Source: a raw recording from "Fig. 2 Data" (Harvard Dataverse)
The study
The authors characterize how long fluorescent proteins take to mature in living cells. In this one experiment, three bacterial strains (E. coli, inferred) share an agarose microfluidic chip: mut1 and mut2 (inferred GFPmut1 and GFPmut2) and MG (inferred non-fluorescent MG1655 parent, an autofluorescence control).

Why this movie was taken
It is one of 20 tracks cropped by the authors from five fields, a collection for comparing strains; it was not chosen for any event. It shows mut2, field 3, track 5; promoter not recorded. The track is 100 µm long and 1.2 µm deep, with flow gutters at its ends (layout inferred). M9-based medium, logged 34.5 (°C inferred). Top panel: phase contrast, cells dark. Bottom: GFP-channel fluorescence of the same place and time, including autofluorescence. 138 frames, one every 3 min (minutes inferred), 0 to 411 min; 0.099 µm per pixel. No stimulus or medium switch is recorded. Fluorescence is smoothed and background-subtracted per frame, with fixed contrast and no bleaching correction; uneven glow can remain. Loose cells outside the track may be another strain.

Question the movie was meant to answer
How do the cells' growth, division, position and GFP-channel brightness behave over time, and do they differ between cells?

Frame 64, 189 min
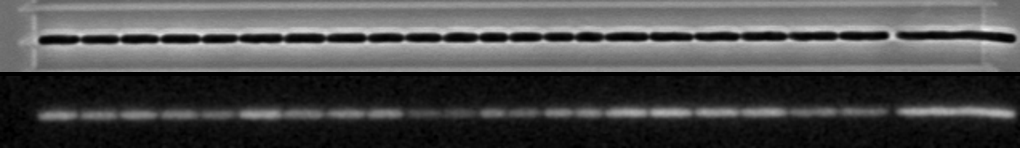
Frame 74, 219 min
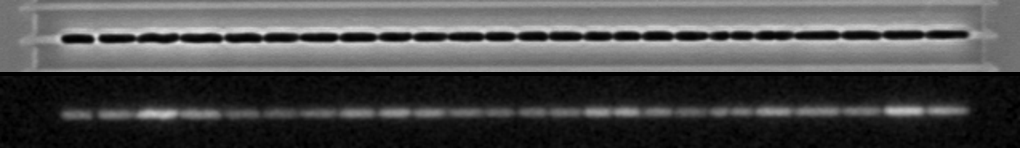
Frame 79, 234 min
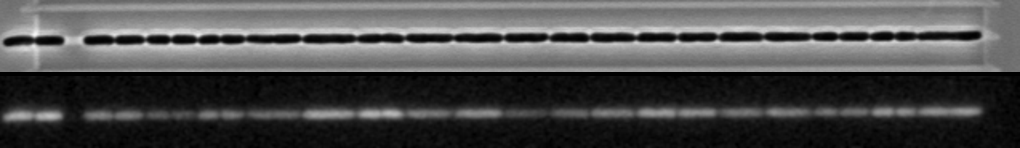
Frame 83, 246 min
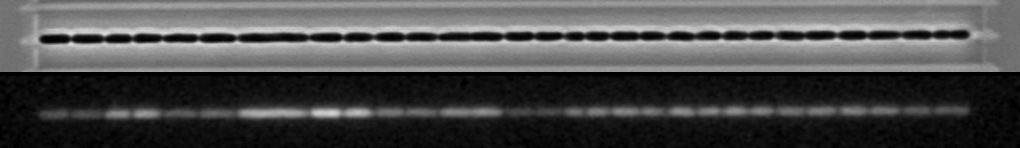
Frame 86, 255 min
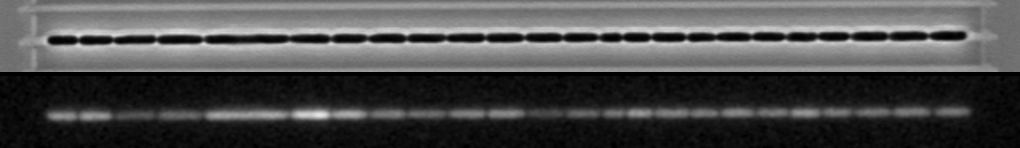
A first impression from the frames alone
Slow-growing lineages of small cells recur beside normally growing neighbours. Seen: paired lineages grew only about 1.4-fold while neighbours nearly doubled; the later family grew about 1.25-fold between 285 and 306 min, versus about 1.55-fold in the central file, and was expelled by 330 min. Neighbours on the outward side grew normally, so local nutrient loss is unlikely. An earlier analysis gave a growth correlation of about 0.7 between successive half hours. Inference: a growth state inherited by sisters, for example from shared damage, stress response or ribosome content. Whether the two episodes are one clade with intermittent expression of the state or independent events is unresolved.

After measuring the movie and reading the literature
Slow growth runs in bacterial families
In single-file rows of bacteria, small families of cells repeatedly slow to less than two-thirds of the usual growth rate; the sister of a slow cell is nearly always slow too, while unrelated cells touching it mostly grow normally.

What cannot be tested comes first: the cause. There is no stress reporter, no regrowth, no unilluminated control, and the source paper could not be opened.

In this track about 30 bacteria lie end to end, so every boundary between cells is a natural marker. I tracked them through 138 frames and built the pedigree.

The observation holds. At 189-225 min two adjacent sisters grew 1.56- and 1.39-fold while the five flanking segments grew 2.0-2.3-fold. At 285-306 min a second family grew 1.24-fold against 1.48-fold for the whole file. Phase mass agrees. Slow cells are born small, about 2.1 against 2.6 um. The reader left open whether this was one clade: the pedigree shows two onsets from mostly fast ancestors.

It repeats in five of five other movies, including two of the non-fluorescent parent, so GFP is not the general cause. Of 133 slow cells among 2050, 115 of 130 measured sisters were also below 0.8 of the median, against 6 of 41 unrelated touching neighbours. Five of those six lie in one movie, FOV003-003, where a local effect cannot be excluded. Pooled growth-rate correlations are 0.81 for sisters, 0.61 mother-daughter, 0.34 cousins, and -0.01 for unrelated cells that touch. Descent explains this better than place.

Is it a passing state? That is not shown. Only 5 of 39 slow cells with measured descendants produced one near normal, and daughters of slow cells went down as often as up (29 and 27 of 75). Follow-up is short because cells leave the track. Onsets, 35 to 60 in 1642 cell-generations depending on strictness, look too frequent for mutation; that is inference.

Sisters exceed mother-daughter similarity in six of six movies, and their within-cycle changes are shared (0.30) although those of cousins (0.03) and unrelated neighbours (-0.11) are not. Simulating a simple inherited growth rate with boundary noise did not reproduce this. I infer that something set in the mother steers both daughters; other noise models and a patch shared only by sisters remain open.

The nearest opened paper, PMC6297224, reports multi-generation slow growth linked to RpoS, which also occurs, more briefly, without RpoS. PMC7932692 reports sister growth memory beyond neighbours. PMC7018508 and PMC9822260 treat excess kin similarity in cycle times. What is left is slow clades, onsets and unrelated flanking cells in one view, and the kinship series for elongation rate: a new case of a known kind, from one chip.

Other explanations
1. Tracking or edge errors at abutting poles: below 3%. Family length and phase mass agree, frames checked, midpoint lengths give the same correlations; simulated boundary noise, with or without a shared septum error, pushes sisters' within-cycle changes to +0.07 or lower.
2. Local nutrient, pressure or position: about 10%. Overall unrelated touching neighbours are uncorrelated, but FOV003-003 is against us: 5 of its 10 unrelated neighbours of slow cells were below 0.8 and r = 0.21. A local effect there is not excluded; elsewhere it was 1 of 31.
3. GFP burden as general cause: rejected for these movies. Two MG movies also show it (28 slow of 661 cells); growth is uncorrelated with relative fluorescence in mut1/mut2 (rho -0.08 to 0.09). MG slow cells are brighter (rho -0.55, -0.42), fitting less dilution of autofluorescence (inferred).
4. Mutation: about 10%. The onset rate (2-4% per cell-generation) looks far too high (established knowledge), but the rarity of seen recovery (5 of 39) does not exclude it for single clades. Needs regrowth or sequencing; cannot be run.
5. Old-pole ageing: real, minor. Old-pole daughters are slower by 0.001-0.003 per frame, 2-5%; it predicts differing sisters.
6. Phototoxicity or device stress as trigger: about 30% as contributor; no unexposed control.
7. RpoS/ppGpp-like state versus ribosome or metabolic noise: cannot be told apart; no reporter.

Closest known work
NEAREST: PMC6297224 (Patange 2018, opened in passages). E. coli in a mother machine show multi-generation slow growth with RpoS pulses; delta-rpoS cells slow about as often but more briefly. Same: recurring multi-generation slow growth without imposed stress. Differs: mother-cell traces; the passages read give no sister, cousin or touching-neighbour comparison.
PMC7932692 (Vashistha 2021, opened in passages): sister machine; sisters' elongation rates differ just after division, reconverge within a cycle, and stay together for several generations (saturation near eight), beyond unrelated neighbours. Same: sister growth memory with neighbour control. Differs: no slow clades or pedigree kinship series in the passages read.
PMC7018508 (Kuchen 2020, opened in passages): mammalian cycle lengths; cousins more alike than ancestry predicts; cites Powell 1958 for bacteria.
PMC9822260 (Hughes 2022, opened in passages): interdivision-time correlations need hidden inherited factors; model allows correlated sister noise; cyanobacteria, mycobacteria, mammalian cells.
PMC6137065, PMC11578582 (search only): old/new-pole asymmetry.
Left as new: slow clades, their onsets and flanking unrelated cells seen in one file in three strains, and elongation-rate kinship beyond a simple inherited rate.

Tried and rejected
GFP level as general cause (MG shows it). Pole age as main cause. Gap-edge measurement as source of sister similarity (midpoint lengths; simulated shared septum error). The two episodes as one continuous slow clade. Simple inherited rate plus measurement noise. 'Reversible state', which I first leaned to, was dropped: 5 of 39 recovered, and one of those five is a founder cell in FOV004-005, possibly start-up lag.
Processing: the movies are enlarged 1.6x and fluorescence smoothed, which blurs edges but equally for sisters and unrelated neighbours; no projection or averaging over time. The crop to one track does not create kinship, but cells lost at track ends shorten follow-up. Limits: six movies, one chip, one day; confidence intervals treat related pairs as independent and are too narrow. The last literature search was refused.

